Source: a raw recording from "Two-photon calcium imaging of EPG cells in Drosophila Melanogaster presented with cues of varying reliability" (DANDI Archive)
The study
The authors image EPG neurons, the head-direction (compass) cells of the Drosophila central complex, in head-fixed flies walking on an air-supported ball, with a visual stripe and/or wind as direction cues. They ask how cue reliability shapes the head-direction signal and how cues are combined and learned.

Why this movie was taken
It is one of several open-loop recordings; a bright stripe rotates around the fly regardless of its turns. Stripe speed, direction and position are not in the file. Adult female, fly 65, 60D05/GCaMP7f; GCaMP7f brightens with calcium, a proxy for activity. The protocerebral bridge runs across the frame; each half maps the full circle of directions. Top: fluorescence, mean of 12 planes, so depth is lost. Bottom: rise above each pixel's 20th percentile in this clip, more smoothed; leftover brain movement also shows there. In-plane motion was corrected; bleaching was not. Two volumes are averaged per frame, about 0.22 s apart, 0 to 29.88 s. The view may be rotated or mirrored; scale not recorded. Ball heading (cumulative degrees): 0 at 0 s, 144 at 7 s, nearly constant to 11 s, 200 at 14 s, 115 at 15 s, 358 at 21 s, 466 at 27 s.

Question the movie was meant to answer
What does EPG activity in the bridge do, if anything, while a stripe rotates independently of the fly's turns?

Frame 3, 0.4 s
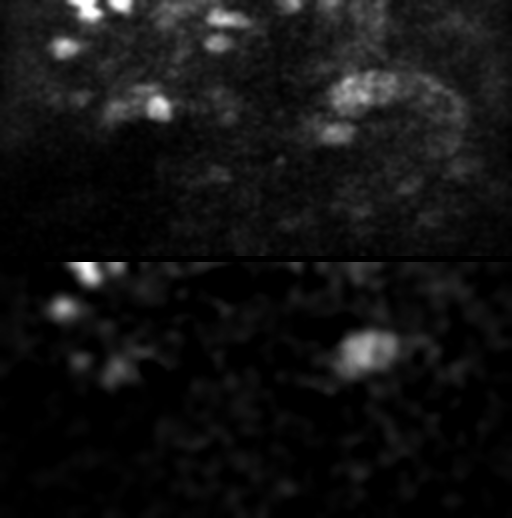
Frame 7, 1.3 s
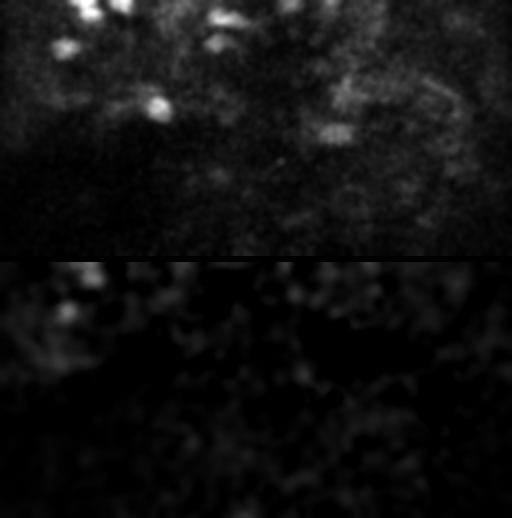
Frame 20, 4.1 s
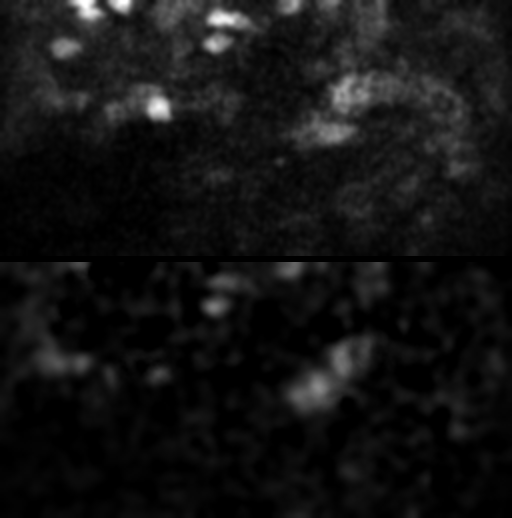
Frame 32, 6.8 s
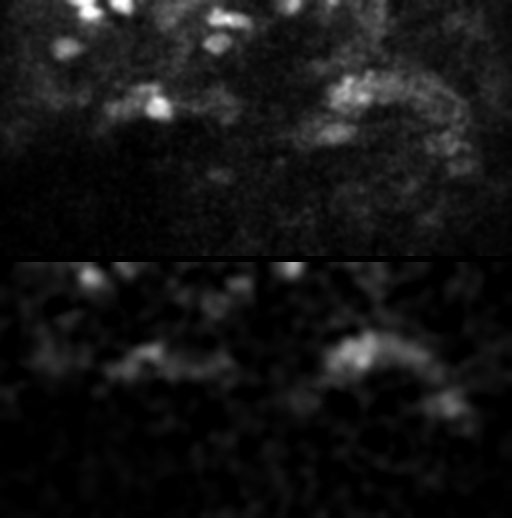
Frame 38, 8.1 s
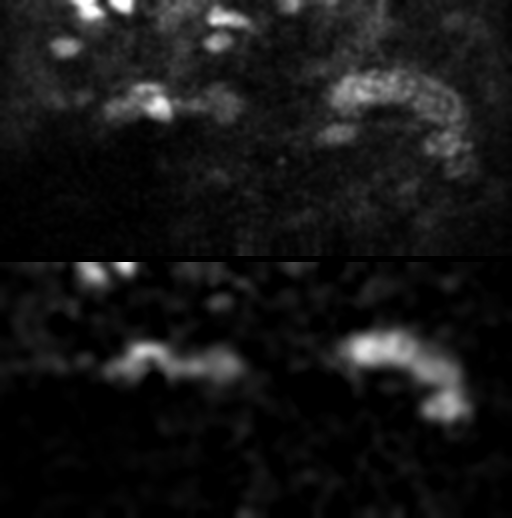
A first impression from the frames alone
The bump may switch between two fixed heading offsets about 140-150° apart instead of drifting at random. Frames and heading: an inner-arch bump goes with a heading near 0-35° (0.4 s), about 158° (12 s), and 350-360° (23-24 s). The first and last of these are nearly the same heading modulo 360. Inference, taking about 45° per glomerulus and inward movement for heading gains: one offset (A) roughly predicts the innermost position at 2-4 s, the two-part bump at 5 s, the outer site at 8.5-10 s (heading 144°), the inner arch at 23-24 s and the outer tip at 27 s. A second offset (B) roughly predicts the inner arch at 11-12 s, the innermost shoulder near 14 s, the crown side at 15-16 s and the outer tip at 20-21 s. The poorly explained shifts (5-8.5 s, 10.5-11 s, 22-22.7 s) would then be switches between A and B, and the two-site frame at 28.4 s both candidates at once. At 6.8 s the tip forms a patch partly separate from the inner arch, close to where A puts it for heading 144°. This would reconcile turning-matched and stationary shifts: self-motion moves the bump while its anchoring flips between two alternatives, perhaps a learned visual mapping and another reference. Positions were judged by eye and two broad offsets can fit much by chance.

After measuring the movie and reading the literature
Two fixed compass offsets not shown in one fly
In one half-minute recording, the gap between a fly's internal compass and its turning piles up around two values, but only 7 of 11 steady stretches sit at either value and random drift gives two such piles about as often, so switching between two fixed settings is not shown.

EPG neurons hold the fly's sense of direction as a bump of activity. Here a stripe rotates regardless of the fly, so vision and self-motion disagree. The first reader proposed that the bump keeps one of two fixed relations to heading and flips between them. The test that would settle the cause, bump against stripe position, cannot be run, because the stripe trace is missing.

What is seen. I followed the bump along both bridge halves, which agree, and subtracted ball heading. The offset has two lobes, 48° and 252°. An early and a late stretch share a similar offset, 242° and 259°, although the fly turned a full circle between them. One abrupt change, at 22.0-22.9 s, happens in both halves while the ball is almost still.

What fails. Only 7 of 11 steady stretches lie within 30° of either offset; four do not, including a long one at 8.3-10.7 s near 315° that the reader assigned to the first state. Drifting surrogates produce two lobes as well (P 0.26-0.34), and headings borrowed from other flies reach 0.82 against 0.807. None of the five other movies shows it beyond drift.

What goes against my reading. Shifting the fly's own heading made the lobes look unusual by two of three metrics; I give this less weight because it does not model slow drift. The surrogate test detects tight states well, but if each state jitters by 40°, which would match the observed score, it detects only 27-47%. Loose two-state behaviour is thus not excluded. Nor is turning clearly in control: coupling is weak and the reversed heading sign fits this clip better. No stripe speed exceeds chance.

Could processing produce it? Image shifts are at most 0.5 px. Averaging 12 planes and two volumes may turn a fast slide into an apparent cross-fade, and one-second heading blurs quick turns. Taking 27 s from a longer experiment can itself make a wandering offset look two-lobed; this is my main explanation.

In two other flies the bump moves near 60, 30 and -190°/s, close to the stripe speeds in the Methods, so vision probably drives it there. For fly 65 the best-supported account is a weakly anchored compass under conflict, with stripe and drift unresolved. The nearest paper I opened, PMC12321575, describes unpredictable bump dynamics in inverted-gain conflict and makes no two-offset claim in the passages read. Nothing new is established beyond one clip of one fly.

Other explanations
1. Two offsets with switching (about 12%, nearly all of it in loose states with about 40° jitter). For: lobes at 48° and 252°, return to A after a full turn, jump at 22.5 s, own-heading shift test. Against: 4 of 11 stretches outside, P 0.26-0.34, other flies' headings as good, 0 of 5 repeats.
2. Bump mainly carried by the stripe (about 15%). For: sibling speeds; weak 60°/s peak (R 0.45); 30°/s component of bridge brightness (0.44). Against: main spectral peak at -35°/s, only 0.19; fit within null. Needs the stripe trace.
3. Imaging artefact (about 3%). Against: shifts at most 0.5 px, both halves move together. Mean of 12 planes and two-volume averaging can blur a fast slide into a cross-fade.

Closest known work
Nearest opened: PMC12321575. Same: cells, indicator, bump-heading offset, variable following under cue conflict. Differs: no two-offset open-loop claim found.
PMC10060160 (opened, passages): mouse head-direction cells reset after cue shifts, revert toward an earlier orientation in darkness, anchor to a rotating landmark. Same: competing anchors and memory of an offset. Differs: mouse, controlled shifts.
PMC12724720 (opened, passages): fly EPG bump-ball offset highly variable in darkness, earlier bump-cue offset usually recovered. Differs: closed loop and darkness.
PMC4704792, PMC7753972: could not be opened; untested leads.
Left as new: nothing established; only the untested possibility of a remembered offset surviving open-loop conflict.

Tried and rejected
Heading-only frame: R about 0.2, reversed sign 0.32-0.39; two-component likelihood is about equal for reversed heading. Pure stripe frame: R at most 0.45. One-step entrainment: P 0.42 and 0.06. Forward turning-plus-stripe model: at most 0.61 at protocol speeds tested, 0.67 at 75°/s, null median about 0.68; it ranks 30, 60 and -195°/s first in three sibling movies, although the fit is poor (0.31) in one. Lags of -0.3 to 0.6 s and 300-400° per half change nothing. My first positive control used white jitter and was too easy; a slower-jitter control shows the loss of power above 30°.

